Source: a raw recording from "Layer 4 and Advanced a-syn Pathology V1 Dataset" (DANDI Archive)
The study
Alpha-synuclein preformed fibrils, which seed Lewy-like aggregates, were injected into mouse primary visual cortex (V1). Neuronal calcium was imaged there in living mice: layer 4 at 3-6 months after injection, and another mouse line at an advanced stage.

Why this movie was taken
It is one of many runs collected to follow V1 activity, not chosen for what it shows. It is a spontaneous activity run in live Scnn1a-Cre:GCaMP8s mouse 1004, 5 months after injection; whether it received fibrils or was a control is not stated. Two-photon imaging shows GCaMP8s, targeted mainly to layer 4 excitatory neurons; it brightens when they fire and does not label aggregates. Left: fluorescence, fixed contrast. Right: same field, dF/F above each pixel's 30th percentile in this clip, black 0% to white +167%; fine speckle is noise and embossed edges are tissue motion. Raw rate 10 Hz; four raw frames are averaged per frame (0.4 s), giving 150 frames, 0-59.6 s, from raw frames 2308-2907 of 3000. Frames were resized, smoothed and rigidly aligned (largest shift 13 px); bleaching was not corrected. Averaging hides fast events. Scale not recorded; the picture may be rotated or mirrored.

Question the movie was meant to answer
What spontaneous calcium activity, if any, occurs in this V1 field, where and when?

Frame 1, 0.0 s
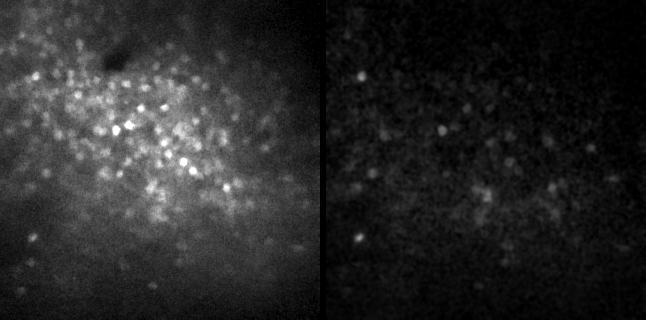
This is a patch of primary visual cortex in a living mouse, mainly layer 4 excitatory neurons, which receive thalamic input from the eye and pass it to neurons in layer 2/3 and within layer 4. When one fires, calcium enters through voltage-gated channels and GCaMP8s brightens, then dims as the cell clears its calcium. No stimulus is presented, so the run asks which neurons are driven by ongoing thalamic and recurrent cortical activity, and whether they fire alone or together. Fibril-seeded aggregates could disturb that balance, but this mouse's treatment is unstated and aggregates are unlabelled.

The labelled somata crowd into an oblique band, probably where the focal plane best meets layer 4 or expression is strongest; the dark gap at its upper edge is probably a blood vessel. Activity is sparse at this moment: a few separate cells stand above their own baselines, most clearly two at one side of the field, one within the band, and a small clump below it, where somata and neuropil may overlap. Most neurons sit near baseline, including several of the brightest in raw fluorescence, whose steady glow may reflect indicator level or resting calcium. One frame cannot tell whether the raised cells are starting or finishing a transient.

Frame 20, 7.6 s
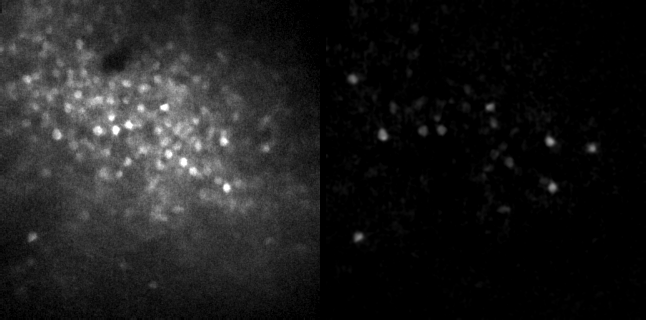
Activity passes from one small set of layer 4 neurons to another, rather than sweeping through the population together. Most cells raised at the start dim by 2.4 s, so that frame probably caught them near or past their peaks; one of the pair at the side of the field fades more slowly, until about 4 s. By 4.4-5.2 s several separated neurons along the band have brightened, and most fade by 6.4 s. At 6.8-7.6 s a largely different set stands out, including two at the band's far flank, while the isolated neuron well below the band and one mid-band cell brighten again.

One neuron at the band's lower end rises by about 2.8 s and stays high to 7.6 s. GCaMP8s usually decays faster than that after a single spike, so the cell is probably firing repeatedly.

The scattered pattern suggests small groups receiving different thalamic or recurrent input. The exchange at 6.8 s needs caution, however: about as many cells fall as rise, within about half a second, and even the quiet somata change their relative brightness in the same step. A small shift of the focal plane therefore probably helped choose which cells stand out. The lower-end neuron passes through that step almost unchanged, so its elevation is better supported.

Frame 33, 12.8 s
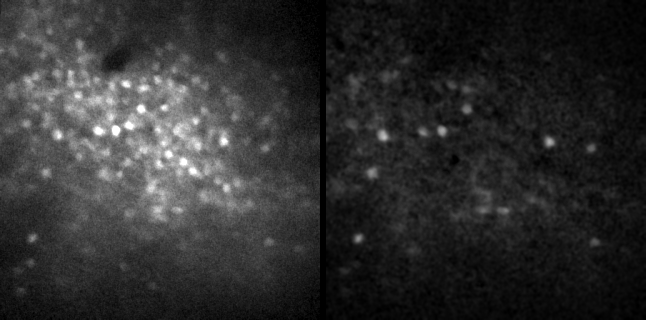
A recurring group of layer 4 neurons stands out: most cells raised at 7.6 s sink toward baseline by 10.4 s, then many rise again together by 11.2 s. They include the neuron at one end of the band, a mid-band pair, the two at the far flank and the isolated cell below. The same cells can therefore return within about 4 s, perhaps through shared thalamic input or recurrent excitation. Their fall is spread over 2-3 s, as expected if firing wanes, but their return begins in a single step at 10.8 s, when quiet somata also change their relative brightness. A focus shift back to a more favourable plane could produce much of that joint return.

Membership is not fixed. The neuron at the band's lower end falls to about half its peak by 10.4 s and is nearly gone by 12.4 s, passing smoothly through the 10.8 s step, so it is probably losing drive. A cell beyond the band is raised at 8.4-10.4 s, as the others fall.

At 12.8 s two more somata brighten and the diffuse signal jumps by about a sixth across the whole field. The tissue is not measurably displaced or smeared then, and the quiet somata keep their pattern, so a brief shared rise in neuropil activity is the likelier source.

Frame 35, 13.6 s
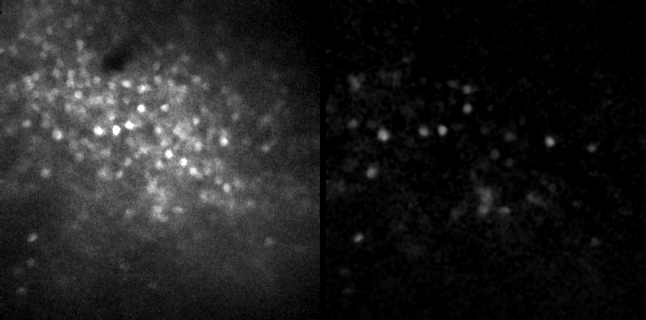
The recurring group of layer 4 neurons stays active while the diffuse signal around it collapses. Between 12.8 and 13.6 s the background falls from about 17% above its usual level nearly to baseline across the field, including its cell-poor margins, yet the mid-band pair, the cell at the band's end and the nearer of the two far-flank cells remain bright. Their signal is therefore not just surrounding glow. Having been raised since about 11.2 s, they are probably still firing, although the focus offset that began at 10.8 s could also hold them up.

A fall this fast and widespread fits a brief burst of shared neuropil activity ending, with GCaMP8s quickly releasing calcium. The tissue keeps its place to well within a tenth of a soma width, and the glow changes more than the contrast of quiet somata does, which argues against both displacement and a simple change in excitation.

The clump below the band does the opposite: it strengthens by 13.2 s and persists, suggesting local activity in overlapping somata and neuropil. A few mid-band cells become faintly visible, while the outermost flank cell and both isolated cells below weaken, so the group may be starting to break up.

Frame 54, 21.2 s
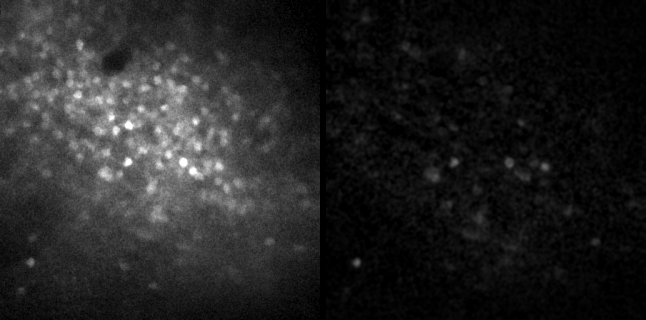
The recurring group of layer 4 neurons falls back toward baseline, and a different set takes over along the band's lower edge. The earlier cells dim by 14.8 s and are mostly gone by 17.6 s, when lower-edge cells begin to stand out; by 19.2 s they are joined by a small cluster near the band's far end. These persist or reappear through 21.2 s, with a dip at 18.8 s. Repeated firing driven by different thalamic or recurrent input could sustain them.

Focus change is a strong alternative for the start of this exchange. Below the band, one isolated cell fades as its close neighbour brightens at about 15 s, then stays raised, with dips, for over 5 s. Quiet somata change their relative brightness at 14.8-15.2 s too, as expected if the plane moved slightly through the tissue. The probable vessel keeps its size and darkness, so any such movement is small. The recurring group's joint fall is therefore weak evidence for shared loss of firing.

The clump below the band fades too. The diffuse signal jumps briefly at 17.2 and 19.2 s, by about 12% across the field, without any sustained population event.

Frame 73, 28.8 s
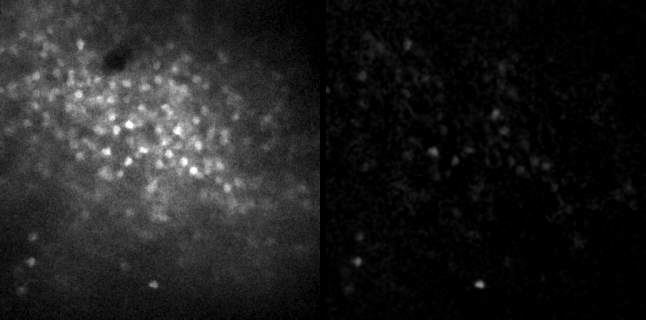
The set of layer 4 neurons along the band's lower edge stays active for several seconds, changing members before it fades. One lower-edge cell is raised throughout and strongest at about 24.8-26.4 s. By 23.2-23.6 s a neighbour joins it and stays about 50-60% above baseline for several seconds, while toward the band's far end one soma dims as the adjacent one brightens. At 25.6 s two more cells along this edge join abruptly, with the isolated cells below, then most weaken through 28.8 s. Such long elevations probably reflect repeated firing under overlapping local or thalamic drive. Quiet somata keep their pattern at 23.6 s, so a focus step does not explain the exchanges there.

The lower-edge cells remain bright at 26.4 s after the diffuse signal, raised at 24.4-26.0 s, has fallen, so surrounding neuropil does not explain them.

A separate neuron far below the band brightens by 27.6 s and peaks at 28.0 s, roughly doubling its signal, and is still strong at 28.8 s as the edge cells fade and a few mid-band cells rise. No change in the quiet somata accompanies it, so this is one of the clearest single-cell transients. The isolated cell that had faded earlier is also faintly visible again beside its still-raised neighbour.

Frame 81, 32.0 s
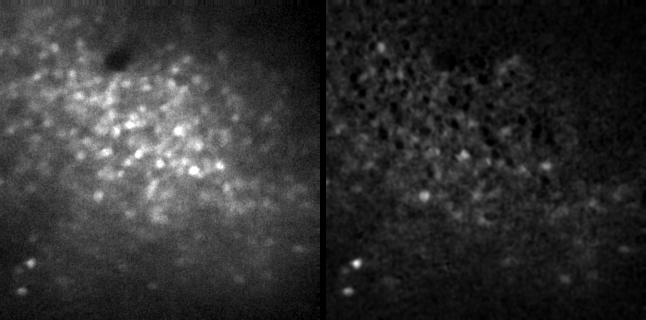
The layer 4 neurons continue their sparse activity until about 30.8 s, after which tissue movement dominates the signal. The neuron far below the band is bright through 29.2 s but nearly back to baseline by 30.0 s while its surroundings hold steady, fitting a brief burst followed by rapid calcium clearance. One mid-band neuron stays raised through 30.8 s, and a lower-edge cell brightens from 30.0 s, probably firing repeatedly.

By 31.6 s the diffuse signal rises, and at 32.0 s many band somata drop below baseline, leaving dark holes in brighter surroundings, while new somata appear. The somata are also slightly stretched along one oblique axis, so the brain is moving within that 0.4 s, and the quiet somata change their pattern more than at any earlier time. Blur and a focus change explain such abrupt loss across many cells better than silencing. The mouse may have moved; any accompanying arousal could also raise neuropil activity, but this frame cannot separate the two.

Among the isolated cells below, one fades as its neighbour strengthens during this shift. They have traded brightness in this way before, so focus change is the likelier cause of that exchange than alternating firing.

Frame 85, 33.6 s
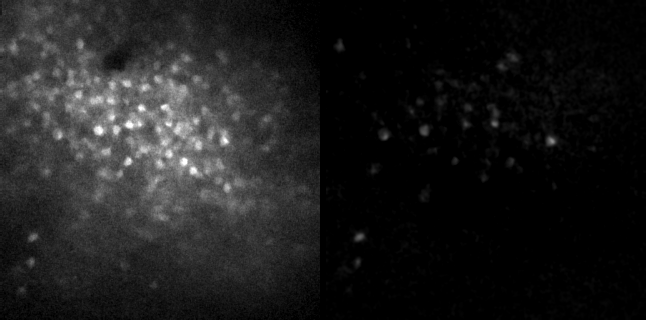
The layer 4 population comes back into view, and several of its neurons are raised when it does. The dark holes where band somata had dropped below baseline shrink from 32.8 s and are gone by 33.6 s, while most of the newly appeared somata fade. Silenced cells would be unlikely to recover together like this, so the tissue probably moved back toward its usual plane. The isolated cells below fit this: one returns as its two neighbours weaken.

The cell at the band's end and one on the opposite side of the band stand out by 33.2 s. By 33.6 s a mid-band pair and others join them, resembling the earlier recurring group. The opposite-side cell goes from baseline to about 50% above it in a single 0.4 s step, just as the quiet somata make their largest change of pattern so far. The same group appeared with smaller steps of that kind at 6.8 and 10.8 s, so its membership may be set partly by which plane is in focus. Its cells may also have fired during or after the movement, perhaps with arousal, but the displaced plane hides when they began.

The diffuse signal drops to baseline or below by 33.6 s.

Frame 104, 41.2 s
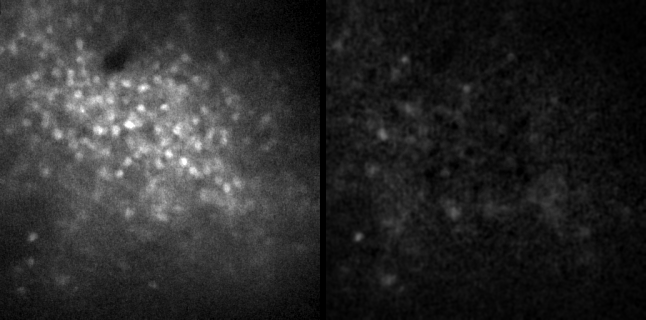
The recurring group of layer 4 neurons winds down over a few seconds, leaving only a few cells active. Most mid-band somata weaken through 34.8 s and are near baseline by 36.0 s. The opposite-flank cell fades more slowly, while the cell at the band's end stays raised through 41.2 s with little weakening. This staggered decline fits cells losing drive at different times better than one focus step. The persistent cell is probably still firing repeatedly, although a lasting plane offset could contribute. Meanwhile two neurons toward the band's upper end brighten at about 36.8 s and stay raised for about 2 s, so new members appear as the group fades.

The diffuse signal jumps at 36.8, 38.0 and 41.2 s, nearly disappearing between, with broad patches below the band at 41.2 s and many mid-band somata no brighter than their surroundings. The tissue moves by less than a tenth of a soma width at these times, too little to create the glow, so brief shared neuropil activity is more likely, perhaps with a small twitch or arousal. Individual cells do not join it widely, so 41.2 s is not clear evidence of population-wide firing. The upper isolated cell below also brightens again then.

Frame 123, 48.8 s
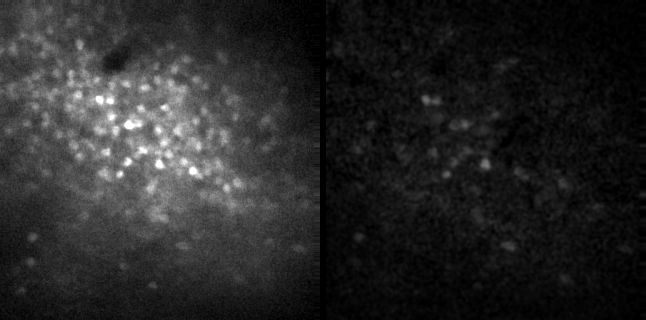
The layer 4 neurons fall nearly quiet and then build up a new active set one cell at a time. The diffuse glow of 41.2 s is gone by 41.6 s, which fits a brief neuropil event and adds no evidence for sustained population firing. The persistent cell at the band's end fades by 42.4 s, but quiet somata change their pattern at 42.0-42.4 s, so a slight focus shift may have helped remove it.

One lower-edge cell is raised from 43.6 to 47.6 s, then weakens. A neuron near the probable vessel brightens by 44.8 s; its neighbour joins over the next second, and both stay raised through 48.8 s, probably by repeated firing. The neuron far below the band, active at 27.6-29.2 s, flares again more weakly at 44.8-45.2 s. Another lower-edge cell appears at 47.6 s and strengthens as mid-band cells join, with a different isolated cell far below visible by 48.8 s.

Staggered starts while the quiet somata hold a steady pattern favour separate neurons gaining thalamic or recurrent drive over one shared burst or focus step. The isolated cells below do exchange brightness at 42.4-44.4 s, but the brain makes a small lasting sideways step at 43.6 s, so that exchange is probably a focus effect.

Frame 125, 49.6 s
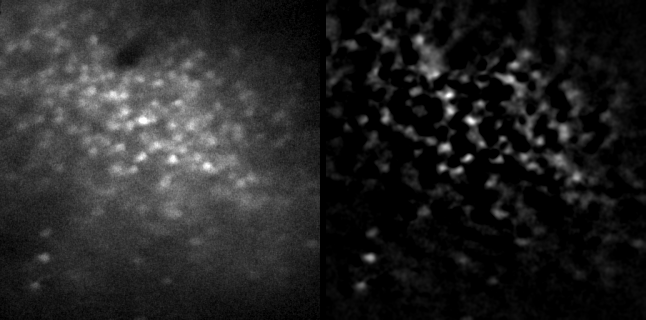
The mouse probably makes an abrupt body movement that pushes the brain sideways under the objective, so layer 4 activity cannot be read from dF/F at 49.6 s. Up to 49.2 s the active set carries on: the neuron pair near the probable vessel and the lower-edge cell stay raised, while the far-below cell fades and a mid-band neighbour weakens. Within the next 0.4 s the vessel, band and isolated cells all shift together by about one and a half soma widths. The dark holes mark places somata have left, and the bright spots largely mark where they landed, so neither shows silencing nor a population burst.

The pair and lower-edge cell remain recognisable in raw fluorescence, though dimmer and blurred. Two of the isolated cells below brighten while their neighbour dims, suggesting the plane also changed depth. Movement is often accompanied by arousal that raises V1 firing, but any such response is hidden here.

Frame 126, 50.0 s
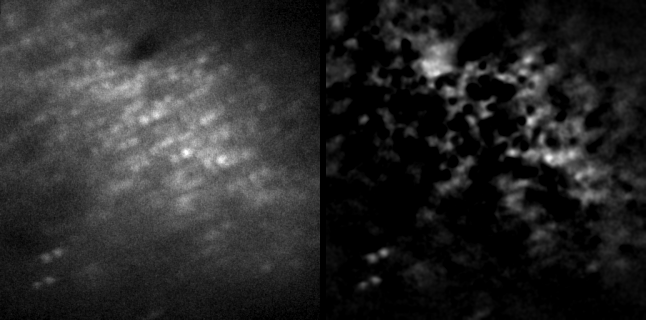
The brain is still being displaced, further in the same direction as at 49.6 s, so movement rather than layer 4 firing dominates this interval. The vessel shifts again and the band's somata smear along one oblique axis. Two isolated neurons below each appear as a pair of spots with matching spacing and orientation. These are almost certainly single cells caught at two positions while the tissue moved within the 0.4 s average, not neighbours firing together.

The broad glow beside the vessel probably arises because fluorescent tissue now covers the vessel's usual dark position, where a low baseline inflates dF/F. Likewise, bright cells pushed toward the band's dimmer margin raise signal there, while the places they left fall below baseline. The third isolated cell has almost disappeared, supporting some depth change too.

Two lower-edge neurons stay recognisable in raw fluorescence, so they may still hold elevated calcium, but blur hides whether they are firing. Any arousal-linked V1 response remains unreadable.

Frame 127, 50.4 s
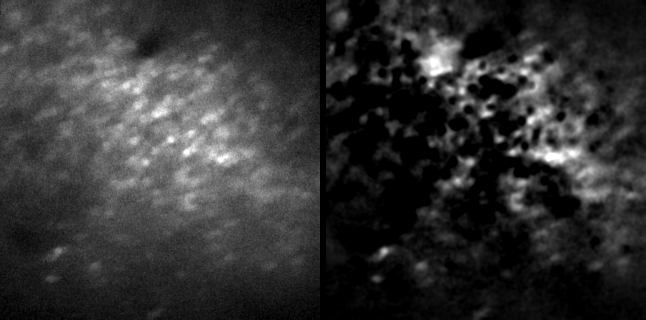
The brain keeps jittering about its displaced position, so the layer 4 somata stay smeared and do not return to their usual places. The average displacement, about three and a half soma widths, barely changes from 50.0 s, but the band's somata are still drawn out along the oblique axis. Each doubled isolated neuron below the band collapses to essentially one spot, at the end of its former pair that lies in the direction of travel; the upper one keeps a faint tail. This supports the reading of single cells caught at two positions.

The uppermost isolated cell does not clearly reappear. Instead a different, normally faint cell beside this group brightens. One cell lost while another appears is hard to explain by sideways smear alone, so the plane has probably changed depth as well.

The vessel stays offset and the dark holes keep their places, as expected if they mark the somata's usual positions rather than silenced cells. Signal beside the vessel and along the lower edge strengthens, which could come from displaced soma light, neuropil or a new depth. The lower-edge neurons are also brighter in raw fluorescence, so they may still be firing, and arousal could add to it, but displacement prevents separating these.

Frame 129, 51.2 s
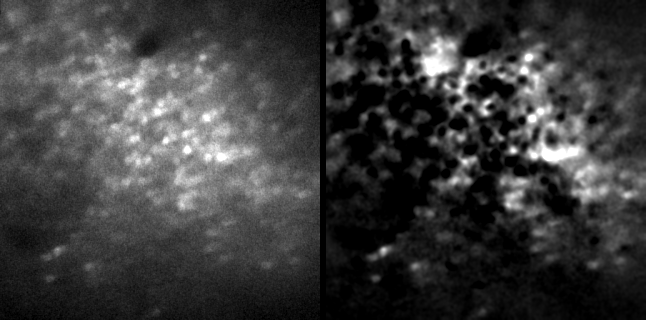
The brain keeps shaking at its displaced position and only begins to steady by 51.2 s. At 50.8 s the layer 4 somata smear along the same oblique axis; by 51.2 s many are more compact, but stretching remains and two positions are still mixed in the average, because the largest isolated neuron below is again doubled. The vessel is still offset by about three and a half soma widths, and the holes at the somata's usual positions remain.

At 50.8 s two isolated neurons below the band are streaked while the normally faint cell beside them is a compact bright spot. Rigid sideways motion should smear all three alike, so that cell was probably in focus for only part of the interval, strengthening the case for a depth change.

At 51.2 s the lower-edge region, two adjacent flank cells and two nearer the vessel stand out strongly. Shifted somata landing on dim baselines, plus residual smear along the lower edge, probably explain much of this. The lower-edge neurons and one flank cell are also bright in raw fluorescence, so firing, perhaps with arousal, could contribute, but smear still hides it.

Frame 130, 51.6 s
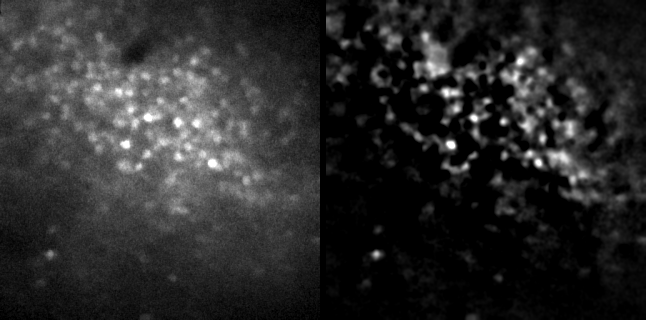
The brain moves about a third of the way back toward its usual place and steadies, so individual layer 4 neurons can be followed again by position. The vessel shifts back and the glow at its usual position weakens, though that glow and the holes persist, so recovery is incomplete. The somata are now much rounder and crisper.

Compared with its own usual level, one lower-edge neuron is about 60% brighter, against about 15-25% just before the movement. Its signal probably rose during the displaced interval, through firing that movement or arousal may have helped drive, although a lasting change in depth could contribute. The broad lower-edge glow resolves mainly into another compact soma plus dimmer surroundings; that neuron was already among the brightest before the movement, so its brightness alone does not show new firing.

The close pair of spots among the isolated cells becomes one, probably one neuron seen twice. The uppermost isolated cell reappears and the normally faint one beside the group fades, suggesting the plane returns toward its usual depth. Surrounding signal falls, particularly below the band, giving no support for lasting movement-linked neuropil activation.

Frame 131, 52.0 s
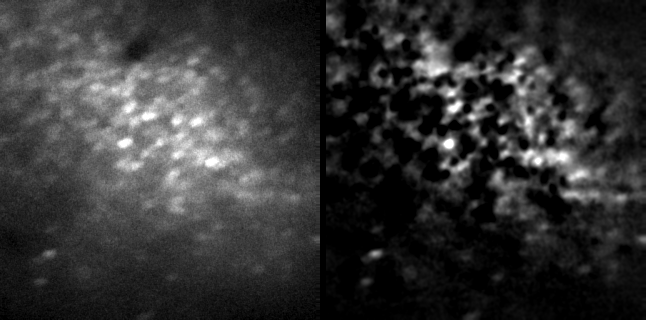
The brain moves again instead of continuing back to its usual place, so layer 4 firing is harder to separate from displacement once more. The somata, round at 51.6 s, are all stretched along one oblique axis, and the largest isolated neuron below the band is drawn out in the same direction. Spikes would not reshape many cells together. The vessel keeps its 51.6 s position on average, the glow beside it strengthens and the dark holes persist, so the return has stalled about a third of the way.

Among the isolated cells, one above the largest fades while one below it brightens, suggesting that depth is shifting too. Two lower-edge neurons remain among the brightest in raw fluorescence despite the smear. One is still well above its own usual level, consistent with raised calcium; the other may simply hold more indicator.

The diffuse signal partly recovers below the band, where it had fallen at 51.6 s. Smeared and displaced soma light probably contributes; arousal-linked neuropil activity remains possible but unproven.

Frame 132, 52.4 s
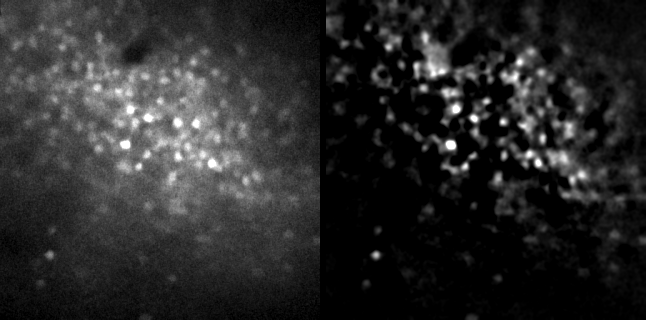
The brain steadies again but stays displaced, so the layer 4 neurons come back into clear view although dF/F at fixed points still mixes neighbours. Stretched somata turn round across the whole band within 0.4 s, and the brightest ones sharpen almost where they were. The vessel remains offset, the glow beside it persists, and dark holes still mark the usual soma positions, so the tissue has paused rather than returned.

The broad lower-edge signal resolves into separate compact neurons, and the diffuse signal falls below the band. This repeats the 51.6 s pattern and makes smear the likelier source of the glow at 52.0 s than a neuropil response.

Two lower-edge neurons stay bright in raw fluorescence whether smeared or sharp. Followed to its new position, one is still about 60% above its usual level, as at 51.6 s, so its calcium is probably held up by repeated firing. The other was equally bright before the movement and may simply contain more indicator. Among the isolated cells, the upper one returns as the lower one dims; sharpening should brighten both, so a small depth change probably continues.

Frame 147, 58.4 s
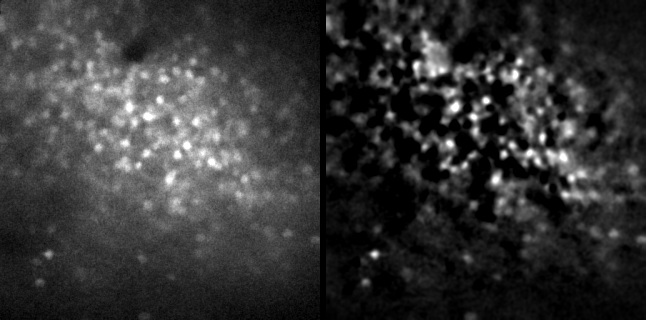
The brain settles at its displaced position, apart from brief jerks that smear the somata at 53.2, 54.0, 55.6 and 58.0 s, and individual layer 4 firing becomes readable between them. Sharp moments share nearly the same position, so each neuron's brightness can be compared over time even though dF/F is still offset.

One mid-band neuron is ordinary at 54.4 s, rising by 55.2 s and bright from 56.0 to 57.6 s; at 58.4 s it is still well above its earlier level. It is probably firing repeatedly. From 56.0 to 57.2 s about a dozen other cells, including the clump below the band and one isolated neuron, also rise modestly while no tracked cell falls comparably, and the clump subsides by 57.6 s. This one-sided rise suggests briefly shared drive to part of the population, though slight depth drift could contribute.

The bright lower-edge neuron fades gradually from about 60% to 40% above its usual level, probably because its firing declines. The other lower-edge neuron stays bright throughout.

At 58.4 s several somata in the band and the clump rise again with the diffuse signal. Shared excitation is possible, but outlines soften slightly, the isolated cells change unequally and the brain had just jerked, so movement could explain it.

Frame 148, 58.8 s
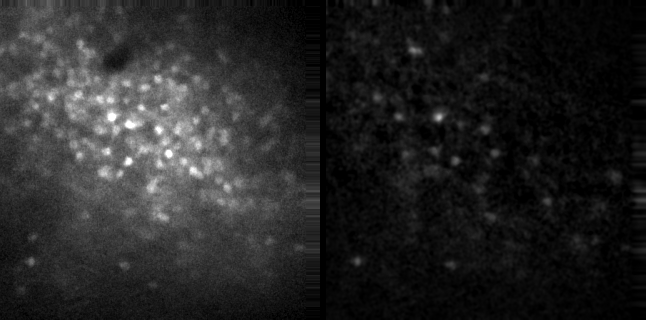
Most layer 4 neurons prove to be near their own baselines once their positions match again, so the crowded activity pattern at 58.4 s was largely displacement. The holes and the glow beside the vessel vanish together within 0.4 s, too uniformly for calcium clearance. The tissue itself has probably not returned: blank margins about one and a half soma widths wide show that alignment now compensates for most of the shift.

What remains is sparse. One mid-band neuron is clearly raised, with weaker signals in a few other band cells, one near the vessel and two isolated neurons below. The raised neuron was already bright in raw fluorescence at 58.4 s, so it was probably firing then. The mid-band neuron that brightened at about 56 s remains raised, more weakly.

The lower-edge neuron that was about 60% above its usual level at 51.6-55.2 s is now only about 25% above it, so its calcium has fallen over several seconds. The other bright lower-edge neuron shows only a small dF/F, suggesting that its raw brightness is mostly indicator or resting calcium. The joint rise at 58.4 s now gives little support for shared excitation, since the clump and diffuse signal drop within 0.4 s. An isolated cell below fades as an upper one appears, so slight depth change may still affect the weaker signals.

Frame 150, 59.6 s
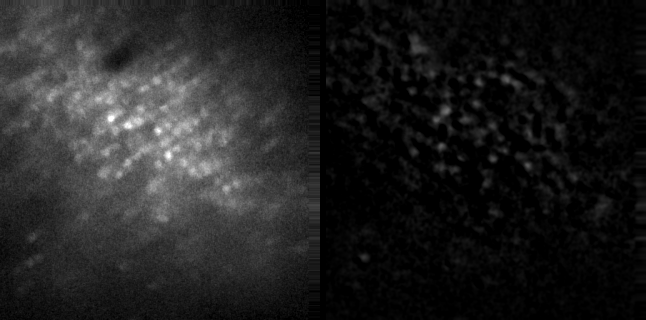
The layer 4 neurons keep their sparse activity until 59.2 s, when the brain probably moves again and hides it. At 59.2 s the raised mid-band neuron and the one near the vessel persist with several weaker band cells, although the somata are already slightly stretched and the isolated cells below dim. Their persistence over two aligned frames supports real calcium elevation, probably from recent or continuing spikes.

By 59.6 s somata across the band are drawn out along one oblique axis, and the main isolated neuron below becomes two spots along that axis, as at 50.0 s. Alignment keeps the vessel near its usual place but cannot undo motion within the average, so the scattered holes and spots are mostly smear. The mid-band neuron's apparent dimming therefore need not mean that it stopped firing.

Over the minute, the best-supported activity is small, changing groups of neurons active for seconds; population-wide firing is not established, and movement limits the evidence for synchrony.

